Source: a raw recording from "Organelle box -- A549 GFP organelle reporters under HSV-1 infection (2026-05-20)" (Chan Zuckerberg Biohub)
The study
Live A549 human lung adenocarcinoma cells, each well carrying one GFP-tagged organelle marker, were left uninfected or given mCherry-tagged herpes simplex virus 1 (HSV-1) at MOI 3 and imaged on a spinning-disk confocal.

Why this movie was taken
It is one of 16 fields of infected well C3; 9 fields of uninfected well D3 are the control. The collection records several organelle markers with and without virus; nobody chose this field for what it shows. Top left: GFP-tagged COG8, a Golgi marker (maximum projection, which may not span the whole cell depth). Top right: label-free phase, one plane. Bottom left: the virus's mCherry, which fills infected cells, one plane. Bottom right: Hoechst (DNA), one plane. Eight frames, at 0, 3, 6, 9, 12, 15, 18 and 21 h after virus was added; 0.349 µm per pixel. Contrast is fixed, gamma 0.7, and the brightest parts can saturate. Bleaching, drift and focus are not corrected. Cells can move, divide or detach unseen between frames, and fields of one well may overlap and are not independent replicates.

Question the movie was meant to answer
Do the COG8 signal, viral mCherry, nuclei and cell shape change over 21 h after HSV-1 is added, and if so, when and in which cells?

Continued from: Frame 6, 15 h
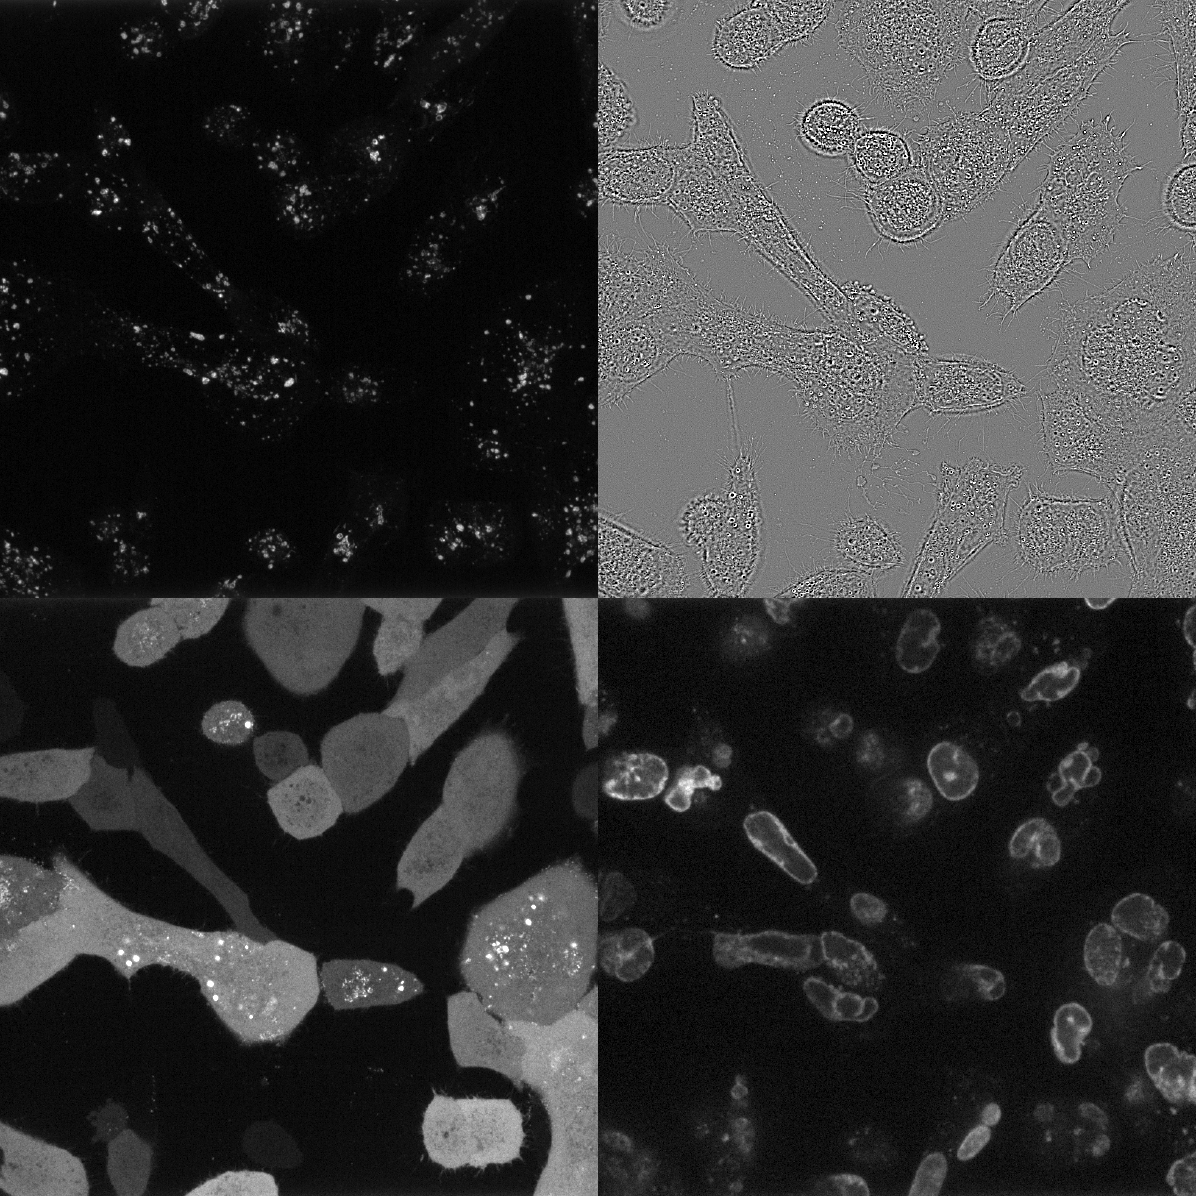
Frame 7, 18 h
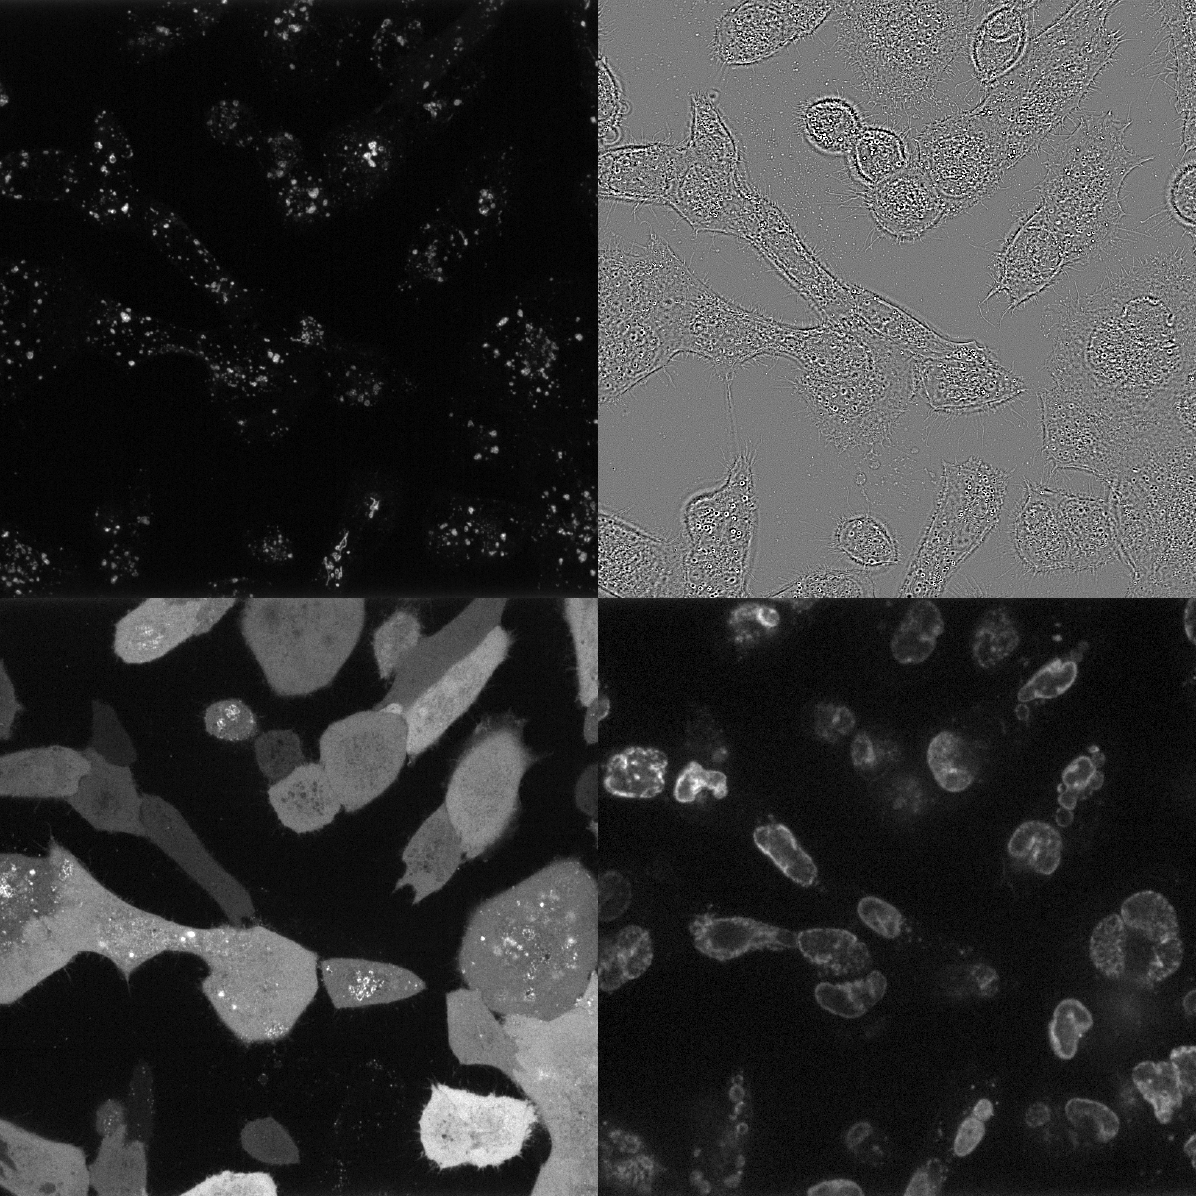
Infection is still progressing, but unevenly between cells whose boundaries mostly hold. The lower-right cell's mCherry has risen sharply, and the small lower cell has gone from faint to clearly positive, probably reflecting different onset times and outputs of viral expression. In the right-of-centre pair one cell has stayed level while its partner has risen about 1.6-fold, leaving a sharp step between them, so their cytoplasms are evidently separate. In the rounded group above centre, two touching cells have drawn closer in mCherry level, but this alone cannot establish fusion.

The multinucleated areas remain intact. In the right one, two nuclei have moved into contact; in the left, one nucleus has shifted roughly 10 µm away from its neighbour, leaving a tapered tail toward it, probably under cytoskeletal pull. In the cell at the left syncytium's tip, mCherry bodies are now concentrated in one cluster, perhaps through transport of lysosomes or autophagosomes.

COG8 remains scattered in infected cells, while the elongated, still mCherry-negative lower cell keeps linked strands, strengthening the association between infection and severe Golgi breakup.

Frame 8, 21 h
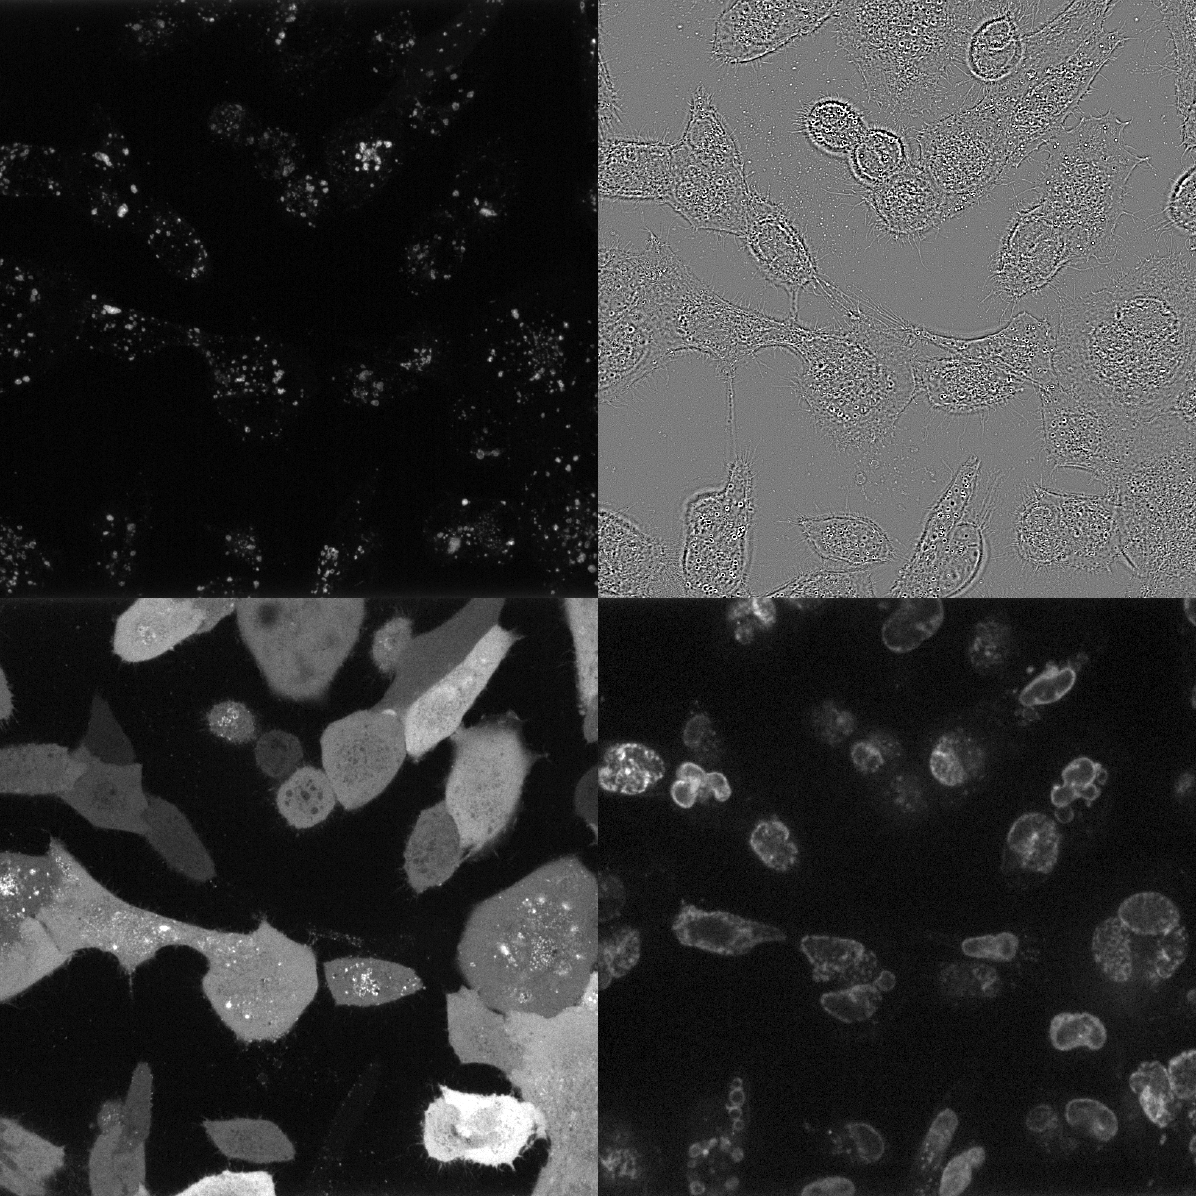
Infection ends the movie with more cells contracting and their Golgi still fragmented, but without widespread lysis or detachment. The tapered cell beside the left syncytium has pulled back its long extension, leaving thin fibres. Its nucleus is shorter and notched and its COG8 puncta are closer together, probably through weakened adhesion under continuing contractility. The dimmer cell of the right-of-centre pair has rounded too. In the rounded group, one cell's mCherry-excluding spaces have enlarged, suggesting vacuole swelling. Several other nuclei are strongly lobed or budded, but most already were in earlier frames, so this is not a new terminal change. COG8 signal is now only about a third of its 0 h level, whereas uninfected cells kept at least 70%, so the marker has been lost as well as dispersed.

Contraction is not universal: the small lower cell has spread while gaining mCherry, and the lower-right cell is nearly saturated. The elongated lower cell is now faintly mCherry-positive and its COG8 strands have become puncta, again placing Golgi loosening before detectable reporter. A cell still without clear mCherry has migrated alongside the syncytium-tip cell, carrying its nucleus and loosely clustered COG8, so motility persists amid infection.

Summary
A compact Golgi ribbon depends on microtubules, motors and membrane traffic; COG8's complex tethers vesicles recycling its enzymes. At 0–3 h most A549 cells kept COG8 in one juxtanuclear cluster. Viral mCherry became detectable by 6 h in a few cells, including a rounded cell with scattered COG8, while cells across the sheet retracted and total COG8 signal fell by about 40%. By 9 h mCherry was brighter and commoner. Some nuclei had peripheral Hoechst rims around dark interiors, which fits replication compartments displacing chromatin (PMC6832731), and multinucleated areas suggested cell–cell fusion. By 12 h most cells were positive and Golgi breakup was general. From 15 to 21 h COG8 remained mostly punctate and fell to about a third of its starting signal, bright mCherry bodies clustered in places, and more cells rounded or withdrew extensions. Most remained attached, without widespread lysis. The dispersed Golgi could reflect dismantled microtubules (PMC2882321) or viral use of secretory membranes for envelopment, and the COG8 loss could reflect host shutoff (PMC7925104); none of these mechanisms was observed here.

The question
All four readouts changed. COG8 was compact at 0–3 h, dimmed and broke up in some cells at 6 h, and was scattered in most by 12 h. mCherry appeared between 3 and 6 h and covered about 5% of the field at 6 h, 27% at 9 h, 45% at 12 h and 57% at 21 h. Nuclear rims appeared at 9 h, chiefly in mCherry-positive cells, and were widespread from 12 h. Retraction began by 6 h, including in mCherry-negative cells. The 6, 9 and 12 h frames show the transition best. Three uninfected fields closed their gaps, kept dividing, kept COG8 clustered and retained at least 70% of its signal, and two further infected fields behaved like this one. Infection is therefore the likely cause, although one well per condition, sampled every 3 h, leaves well effects, focus and cell identities uncertain.

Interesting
First, COG8 dimmed across the field by 6 h, before most cells had detectable mCherry, and it loosened early in an elongated lower cell. A cell above the left syncytium, probably the later migrant, had loose COG8 without clear mCherry through 21 h. Early viral action or bystander signalling could explain this; culture stress is less likely, since control cells did not do it. Confidence is moderate; sensitive immediate-early staining and UV-inactivated virus would test it.

Second, the multinucleated areas kept sharp mCherry boundaries with several touching infected neighbours, so fusion may be selective or stop early. Matching mCherry is weak evidence for fusion: the right-of-centre pair matched at 15 h and then diverged. Confidence is low to moderate, since multilobed nuclei predate infection. Membrane labelling, differently coloured cell populations and gB or gD blockade would test fusion.

Third, mCherry stopped rising at very different levels. In the right-of-centre pair, the brighter cell at 12 h stayed level through 21 h while its late-starting partner climbed to nearly twice its level. Viral genome dose, onset time or failing synthesis could set this ceiling. Confidence in the plateau is fair, in its cause low; a synthesis-reporting pulse label and genome counts per cell would separate these.

